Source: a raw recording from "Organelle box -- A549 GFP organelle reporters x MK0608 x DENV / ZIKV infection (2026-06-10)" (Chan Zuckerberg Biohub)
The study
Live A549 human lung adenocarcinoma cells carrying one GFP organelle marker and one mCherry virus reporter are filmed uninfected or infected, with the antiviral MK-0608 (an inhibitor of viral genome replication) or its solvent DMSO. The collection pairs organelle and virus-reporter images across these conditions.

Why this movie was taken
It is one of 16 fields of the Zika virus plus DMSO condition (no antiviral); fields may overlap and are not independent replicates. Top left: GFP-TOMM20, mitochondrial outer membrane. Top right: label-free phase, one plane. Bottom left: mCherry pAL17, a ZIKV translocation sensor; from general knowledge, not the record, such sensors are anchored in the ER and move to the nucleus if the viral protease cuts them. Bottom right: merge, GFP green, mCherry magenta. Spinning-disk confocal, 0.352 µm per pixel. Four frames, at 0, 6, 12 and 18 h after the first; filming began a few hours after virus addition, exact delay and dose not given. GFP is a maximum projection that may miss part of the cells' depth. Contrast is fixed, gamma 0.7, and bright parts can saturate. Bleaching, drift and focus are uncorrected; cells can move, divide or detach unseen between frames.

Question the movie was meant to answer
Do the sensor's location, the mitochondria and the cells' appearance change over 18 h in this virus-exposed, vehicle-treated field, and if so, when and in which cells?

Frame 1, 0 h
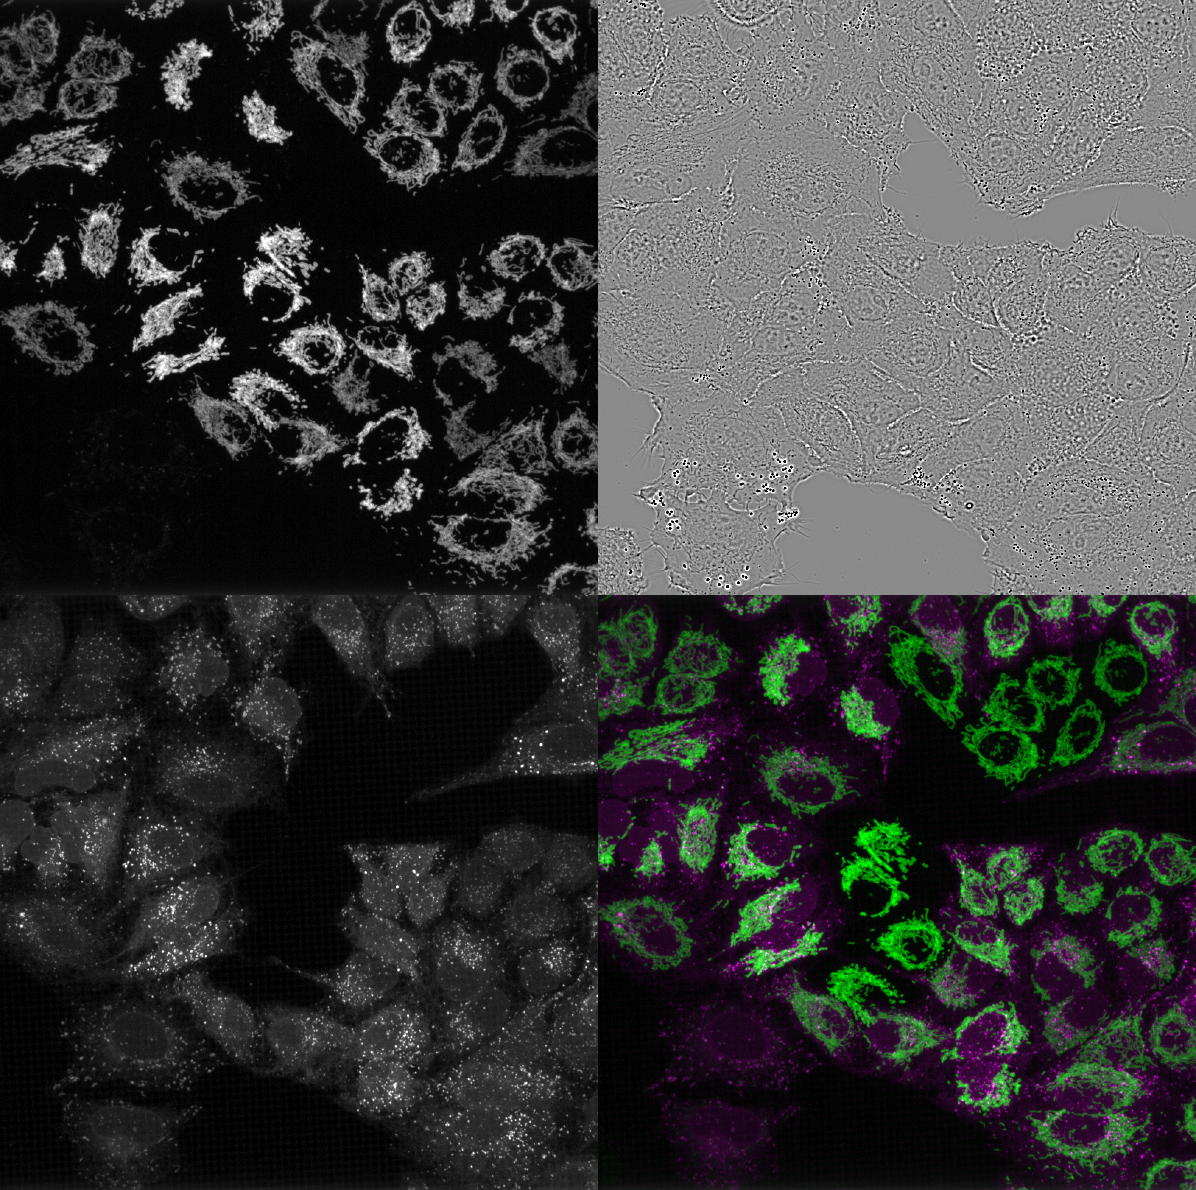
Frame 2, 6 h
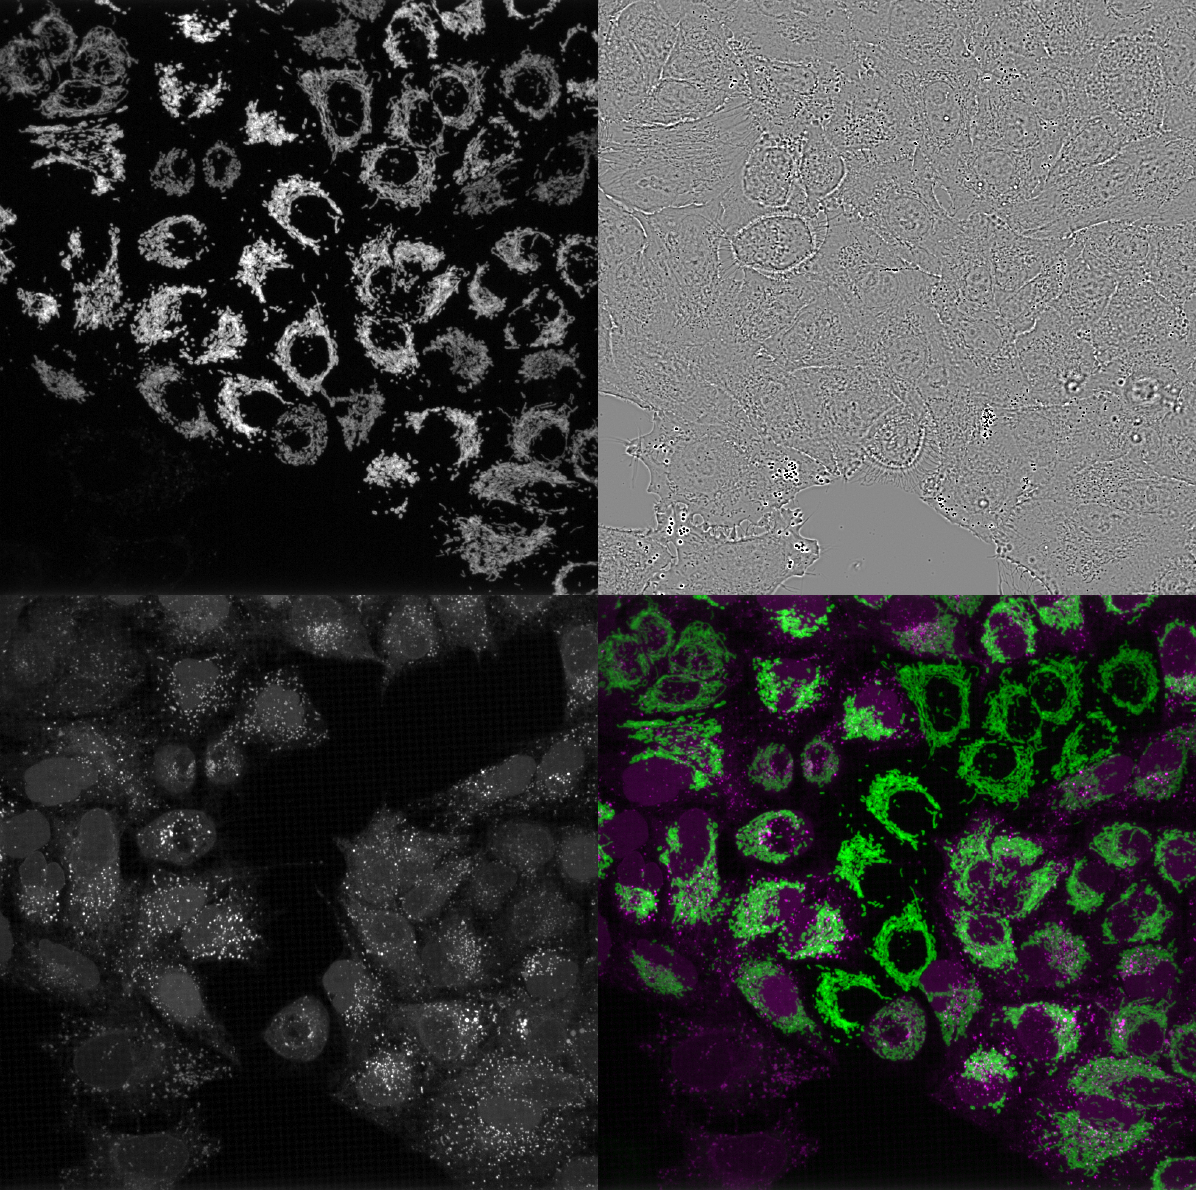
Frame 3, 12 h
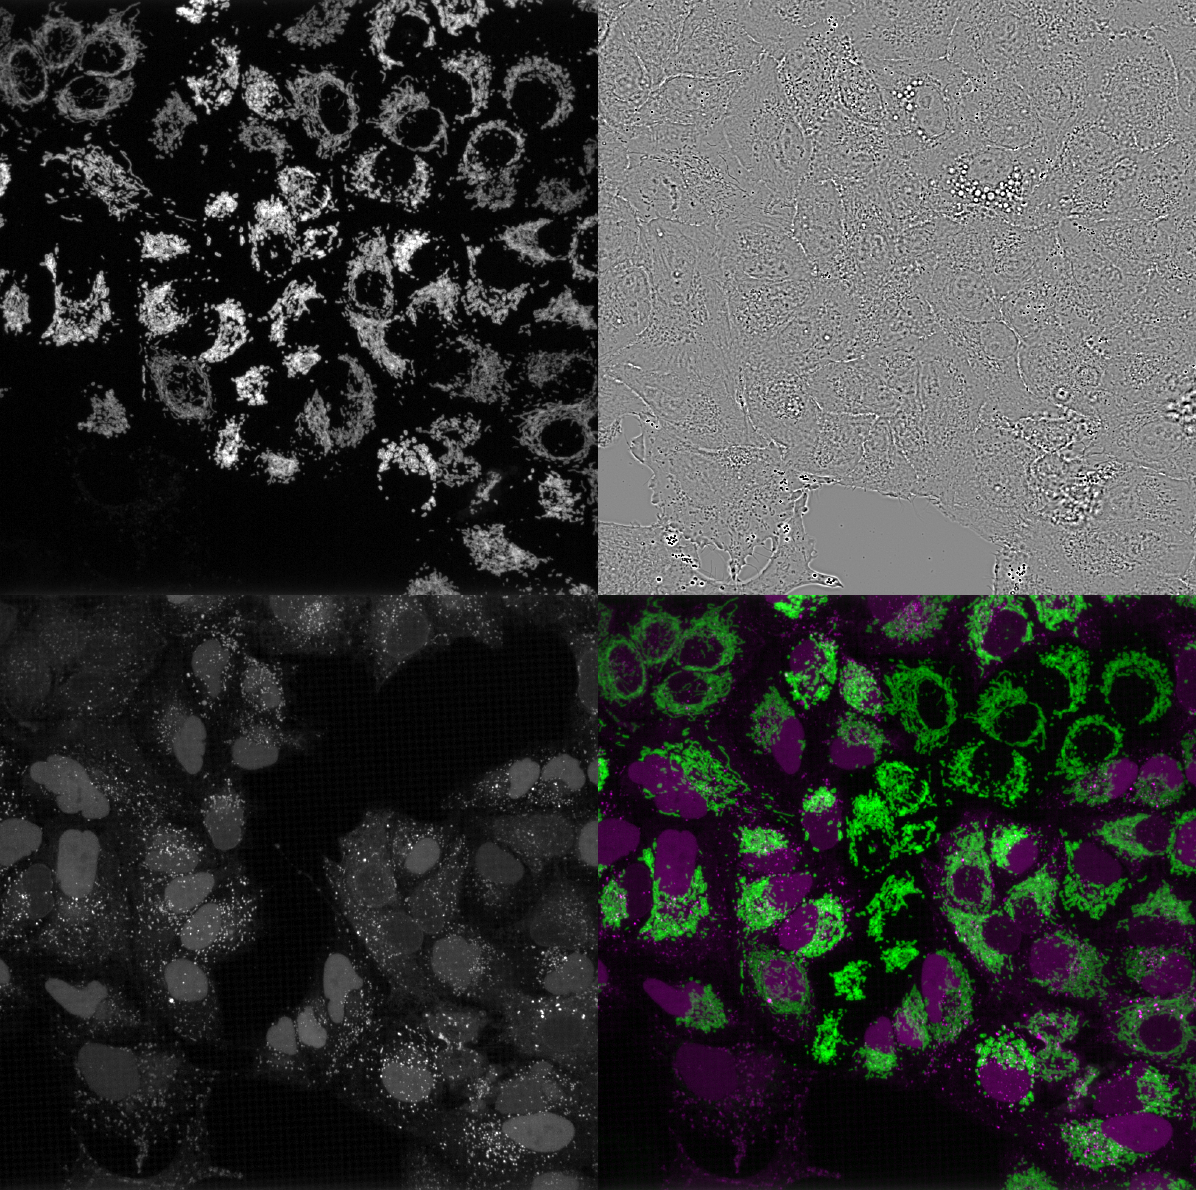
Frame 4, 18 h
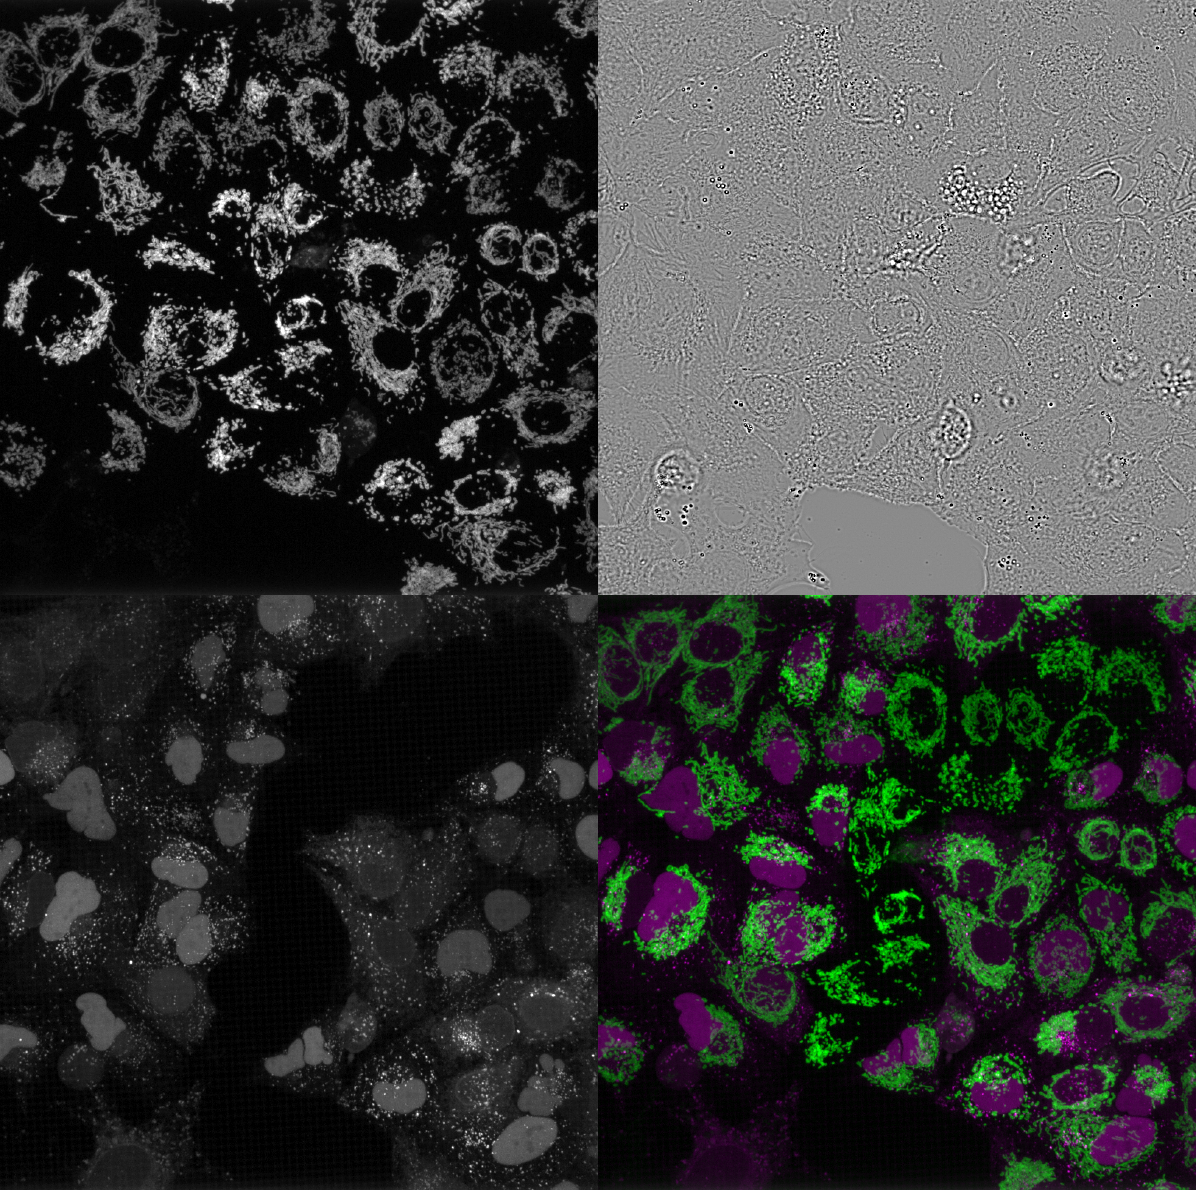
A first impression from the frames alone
A sensor-filled nucleus loses about half its signal while most other responders brighten. Seen: this nucleus is clearly filled at 12 h and much dimmer at 18 h. Its mitochondria stay in long threads, and the cell stays attached beside neighbours whose nuclei brighten. Known: cleaved sensor should stay nuclear unless it is degraded, exported, diluted by division or released when the nuclear envelope fails. Inference: candidates are falling protease activity or an antiviral state that cuts translation, faster reporter turnover, a transient envelope breach, or replacement by a neighbour. Intact mitochondria argue against ordinary death. A cell controlling infection would be the most interesting reading, but this is one cell at two time points.

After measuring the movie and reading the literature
One infected cell's sensor-filled nucleus enlarges and dims
In one Zika-exposed cell the nucleus lost half its red sensor brightness between 12 and 18 hours while its outline grew, its cytoplasm became somewhat brighter and the cell as a whole lost less than a fifth of the sensor signal; the cause is not known.

The tests that would settle the cause could not be run: frequent imaging, an envelope or DNA marker, full stacks, a death marker and viral staining. What follows is one cell and a 6-h gap.

The dimming is real. One of 18 hand-tracked filled nuclei falls between 12 and 18 h: its median goes from 171 to 87, ratio 0.49. The other 17, chosen among nuclei still filled at 18 h, give 0.98-1.62. Two further bright responders also lost signal and look dying or lost, so the target is unusual mainly in keeping long, sharp mitochondria.

It is very probably the same cell from 12 to 18 h: same place, same dim threads, summed TOMM20 462 then 459, no sister seen. The link to 6 h is less sure.

From 12 to 18 h the nuclear outline grows from 179 to 253 um2, while nine controls change by -25% to +5%. The nuclear-to-cytoplasmic ratio falls from 6.2 to 2.1, and total sensor falls by only 12-19%. This favours dilution and weaker retention over loss of half the sensor.

Several measurements weaken that reading. At 6 h the nucleus was already 245 um2 and the cytoplasm already 38, the 18 h values, so 12 h may be the odd time point. The nuclear sum falls throughout, 254, 226, 163. Cytoplasmic gain covers only 10-35% of the nuclear loss. The ring around the nucleus rises little, 36 to 40.

The display and projection matter. The record says GFP is a maximum projection and does not say how mCherry was made. Summed grey levels are therefore not true amounts, and a change in nuclear height could alter totals and N/C. Hand outlines and gamma add error. These could produce part of the apparent redistribution; they are unlikely to produce the halving while neighbours brighten. Red sharpness fell over the movie, and two non-responder nuclei dimmed by about 10%.

No clear repeat was found in 3 of 3 other infected fields opened; one milder candidate exists in C5_5, and not all candidates were reviewed.

The record does not mention it. The nearest paper opened, PMC5850402, already says that nuclear sensor can weaken in infected A549 cells, and attributes it to expression or stability. Only the measurements in this one cell are added. Swelling with leakage leads at about 40%; turnover, early death and infection control remain open.

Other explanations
1. Lower expression or faster reporter turnover, with or without an antiviral state (about 25%). For: total and nuclear sum fall; most of the nuclear loss is not recovered in cytoplasm; named as the reason for weakening in A549 with a similar sensor. Against: total loss is only 12-19% and cytoplasm does not fall. Untested.
2. Early death or membrane failure (about 20%). For: the two other bright responders in this field that lost signal look dying or lost; rounded nucleus. Against: sharp threads, full TOMM20, still attached. No death marker.
3. Falling protease activity or infection control (about 7%). For: long threads, attached, cytoplasmic sensor back at its 6 h level. Against: stopping cleavage does not remove sensor already nuclear unless it is also turned over. Untested.
4. Mitosis or failed division within the gap (about 5%). Against: no sister seen, TOMM20 sum not halved.
5. Replacement by another cell (about 2%). Against: position, threads and TOMM20 sum agree.
6. Focus or bleaching as the whole cause (about 1%). Against: neighbours brighten; local change of height for this nucleus is not fully excluded.

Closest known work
Nearest: PMC5850402 (opened). ZIKV-NLS-GFP cleavage sensor in ZIKV-infected A549, imaged every 10 min; infected cells can be followed "even if the nuclear signal subsequently weakens because of decreased expression or stability (Movies S2 and S3)"; over half of cells died within 16 h of translocation. Same: virus, cell line, sensor type, later weakening. Left as new: only the one-cell measurements of nuclear area, N/C and total; none is reported in the text read. Its movies were not available.
PMC7354628 (opened): ZIKV and NS2B3 alter nucleoporins and nuclear-envelope appearance in Huh-7. A possible route to weaker retention; no leaking sensor.
PMC9640912 (opened): FlavER sensor in DENV infection; nuclear signal keeps rising; no loss in the passages read.
PMC4962089 (abstract only): ruptures in lamin A/C-deficient cells mix nuclear and cytoplasmic components; no infection.
PMC13761373 (abstract only): NLS-GFP time-lapse of nuclear blebs and rupture; no infection.
PMC7785723 (abstract only): ZIKV fragments mitochondria in neural cells; this cell keeps threads.

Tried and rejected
My first version said the dimming was mostly swelling plus sensor reappearing in cytoplasm. Withdrawn: the cytoplasmic gain covers only 10-35% of the nuclear loss in projected sums, and nuclear area and cytoplasm at 18 h match 6 h. Replacement and ordinary division: unlikely. Field-wide bleaching or focus: neighbours brighten. Loss of half the cell's sensor: not seen, total falls 12-19%. Automatic tracking gives many false losses and labels objects in the uninfected field; used only to propose candidates.

